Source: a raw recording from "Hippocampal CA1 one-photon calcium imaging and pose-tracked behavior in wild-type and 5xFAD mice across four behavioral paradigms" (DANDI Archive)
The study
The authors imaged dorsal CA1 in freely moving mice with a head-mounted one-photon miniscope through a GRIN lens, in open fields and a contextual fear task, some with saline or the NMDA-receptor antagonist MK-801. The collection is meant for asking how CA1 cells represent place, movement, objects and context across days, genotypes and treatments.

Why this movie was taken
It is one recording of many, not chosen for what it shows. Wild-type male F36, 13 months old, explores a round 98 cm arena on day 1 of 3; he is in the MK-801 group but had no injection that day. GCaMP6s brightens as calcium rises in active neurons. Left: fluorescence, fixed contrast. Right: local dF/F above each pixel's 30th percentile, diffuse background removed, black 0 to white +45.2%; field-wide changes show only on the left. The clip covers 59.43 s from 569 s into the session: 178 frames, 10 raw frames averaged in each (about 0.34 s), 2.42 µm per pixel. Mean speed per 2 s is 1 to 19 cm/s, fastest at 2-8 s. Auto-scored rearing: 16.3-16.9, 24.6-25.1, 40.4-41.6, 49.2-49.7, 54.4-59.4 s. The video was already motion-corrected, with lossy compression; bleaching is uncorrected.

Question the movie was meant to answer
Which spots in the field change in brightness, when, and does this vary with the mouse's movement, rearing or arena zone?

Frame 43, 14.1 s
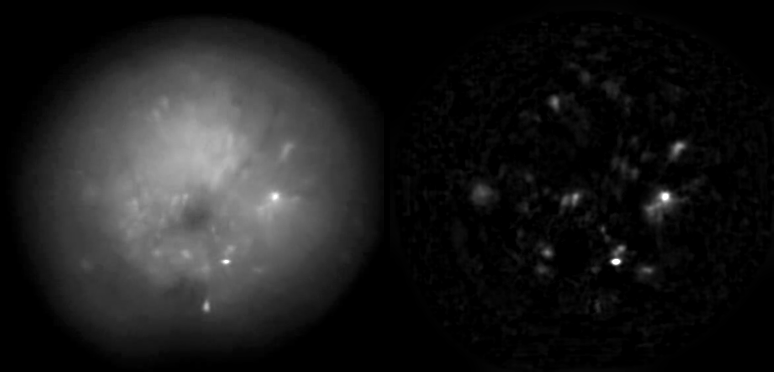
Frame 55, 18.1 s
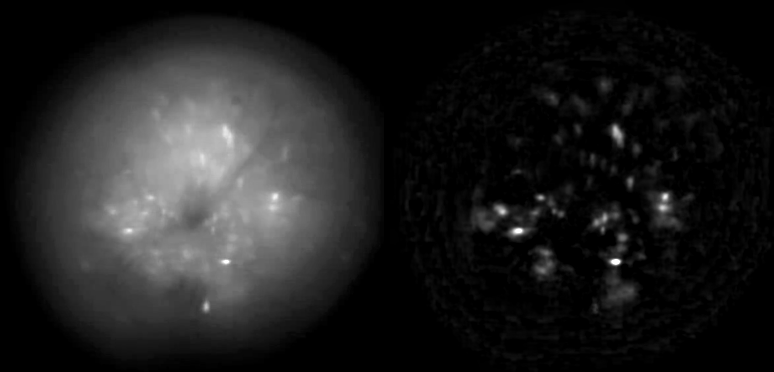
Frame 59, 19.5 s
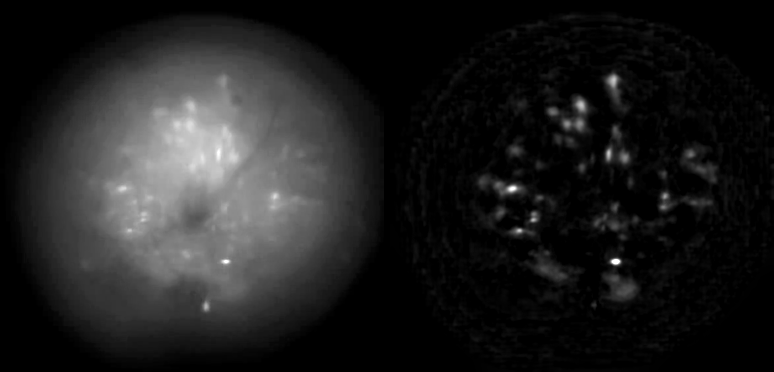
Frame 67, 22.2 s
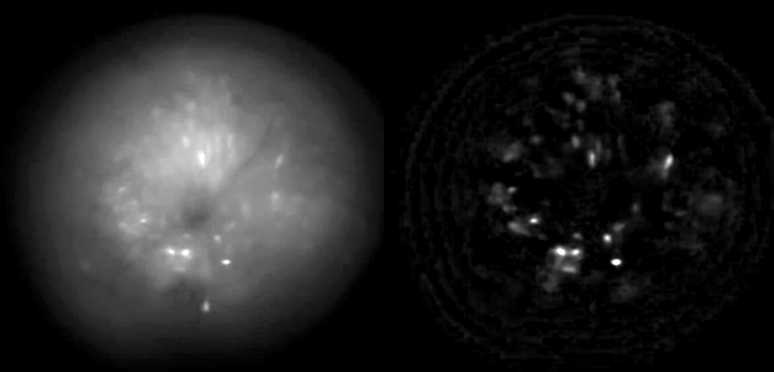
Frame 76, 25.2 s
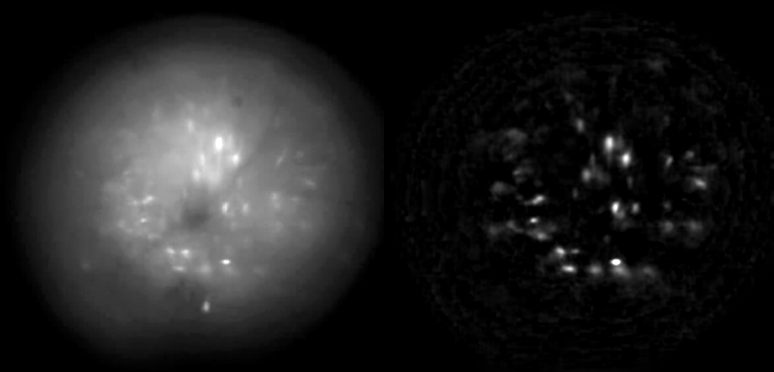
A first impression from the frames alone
One right-hand cell fires strongly in each of the slowest spells and not in the fast run: candidate immobility-preferring CA1 cell. Seen: the strong right-hand signals described separately in the notes at 13-17 s (weaker by 18.5 s), 42-47 s and 58.8-59.4 s fall on the same spot in the close-ups. The mouse was then at about 2-3, 1 and 1 cm/s. The spot is not strongly lit in the sampled frames of the 2-8 s run or the 10-11 cm/s stretch near 22 s, and is only faint near 49-52 s. This runs against the population, whose active count falls at low speed. Established: in other work a minority of hippocampal cells fire preferentially during immobility, some coding the place where the animal stops. Inference: this could be such a cell. Alternatives are a place field where the mouse happened to pause, or coming down from a rear: two of the three episodes begin near a rear's end, but the 13 s one starts before any rear. An elongated upper-right source is lit with it at 14-15 and 44-47 s but not at 59.4 s, so the link is not simply shared haze.

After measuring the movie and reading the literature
One cell bright at three pauses, unproven
In this one-minute clip, one cell of 114 measured spots gave its three strongest signals while the mouse moved slowly, but it probably also gave a weaker one in a fast run and stayed quiet through several slow seconds, so chance or place could explain it.

Whether this cell prefers stillness cannot be decided here: position, fine speed and the rest of the session were not supplied, and the clip holds three large events.

What is seen. One compact source right of the dark patch produces all three. Its centroid is steady, its onset images match at r = 0.96 or better and the field shifts at most 0.3 pixel. Onsets are abrupt, at 13.8 s (second rise near 15.5 s), 42.0 s and 59.1 s, with mean speed about 3, at the step from 5 to 1, and 1 cm/s, each followed where visible by slow GCaMP6s decay. It is 1 of 114 spots with a large onset in all three slow spells. The events are in raw fluorescence; averaging and baseline subtraction could not have made them, though display clipping makes the peaks lower limits.

What does not hold. At 6.0 s, at 14 cm/s, the spot brightens with a close neighbour; separate peaks suggest a smaller event in this cell, but another unmixing gives most of it to the neighbour. From about 54.4 to 58.4 s, at 1 cm/s and scored as rearing, the cell stays low. Stillness is thus not sufficient, and probably not necessary.

Selection. The trace is negatively related to log speed (r = -0.45, p = 0.007, sixth of 120), more weakly to linear speed (p = 0.056), and amplitude-weighted onset speed is ordinary (p = 0.31). Shifting behaviour in time gives on average 1.4 spots of 46 whose top three onsets are slow, against one seen. That null ignores that cells here fire less at low speed. Keeping the population's onset times, 0.10-0.33 such spots are expected, and at least one occurs in 10-29% of draws: suggestive, not significant. No spot of 46, this one included, has all its onsets in slow time. None of four other movies exceeds its null for slow-preferring spots. A match in the same mouse a month earlier is not secure.

Inference. Chance or a place field where the mouse paused is likeliest (about 65% together); a true low-mobility cell about 28%. That would be ordinary: in the nearest paper opened, PMC9744181, 40% of wild-type CA1 neurons were low-mobility by calcium amplitude, and CA1 location coding in immobility is reported. Nothing new is established. The record describes no such cell and no source paper was found. The archive's whole-session traces could settle it.

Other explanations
1. Low-mobility-preferring CA1 cell (about 28%). For: the three largest onsets are slow although the field fires less when slow; per-cell probability about 0.004-0.006 before selection. Against: 10-29% after selection, a probable event at 14 cm/s, low for about 4 s at 1 cm/s. Cell type unknown: CAG promoter.
2. Place field at the pausing site (inside the 65%). For: mean speeds allow only roughly 30 cm of path between 42 and 59 s. Unknown: about 165 cm of path separates 14 and 42 s, no coordinates. Low signal at 54.4-58.4 s, at 1 cm/s just before the 59 s event, is not explained by place alone.
3. Rear-related firing (about 5%). For: 42 s onset at a rear's end, 59 s within a rear. Against: 13.8 s precedes any rear; no comparable onset at the 16.3, 24.6 or 49.2 s rears.
4. Artefact (under 2% for the three large events). Averaging 10 raw frames blurs onset time to about 0.3 s but cannot create a 50-76 unit step at one fixed spot; the events are in the left fluorescence panel, so baseline subtraction in the right panel did not make them. One-photon projection does mix depths: it can explain part of the 6.0 and 17.5-20 s signals, and out-of-focus light from a cell directly above or below with the same outline cannot be excluded. Excerpting matters most: a 59 s clip of a 12 min session with three events makes an apparent preference easy to obtain.

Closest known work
Nearest: PMC9744181 (opened): miniscope imaging of CA1 pyramidal cells in mice in a novel open field; 40% of wild-type neurons classed as low-mobility by calcium amplitude (<5 versus >=5 cm/s), high-mobility cells commoner. Same preparation and kind of cell; it uses whole 10 min sessions with shuffles, here three events in one clip. Left as new: nothing established.
PMC13400744 (opened at passages): CA1 place cells in head-fixed mice keep coding location in immobility through a state-modulated subset; differs in head fixation and electrophysiology.
PMC6989659 (opened at passages): rat negative-speed principal cells, with the lowest proportion in CA1; immobility under 2 cm/s excluded.
PMC10641898 (opened at passages): head-fixed mouse CA1; event rate rises from rest to running, like the population trend here.
PMC6428725 (abstract only): interneuron dendrites in locomotion and immobility.
PMC5037107 and PMC5978794 could not be opened.

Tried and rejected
Field drift: at most 0.3 px. Different footprints for the three episodes: rejected. A first top-three test returned no spot because the 42.0 s onset falls on a 2 s bin edge; with one-frame tolerance it returns this one, so the result depends on that tolerance. The time-shift selection null was replaced as the main test by the rate-preserving one, which is less favourable to chance. Fixed-shape unmixing and the free two-Gaussian fit disagree on this cell's share at 6.0 s; left open. Matching to rec_16239856: global alignment puts a spot 2.2 px away, local alignment prefers a shift of about 8 px; not accepted. Not run for want of data: place, time since stopping, whole-session and three-day tuning.

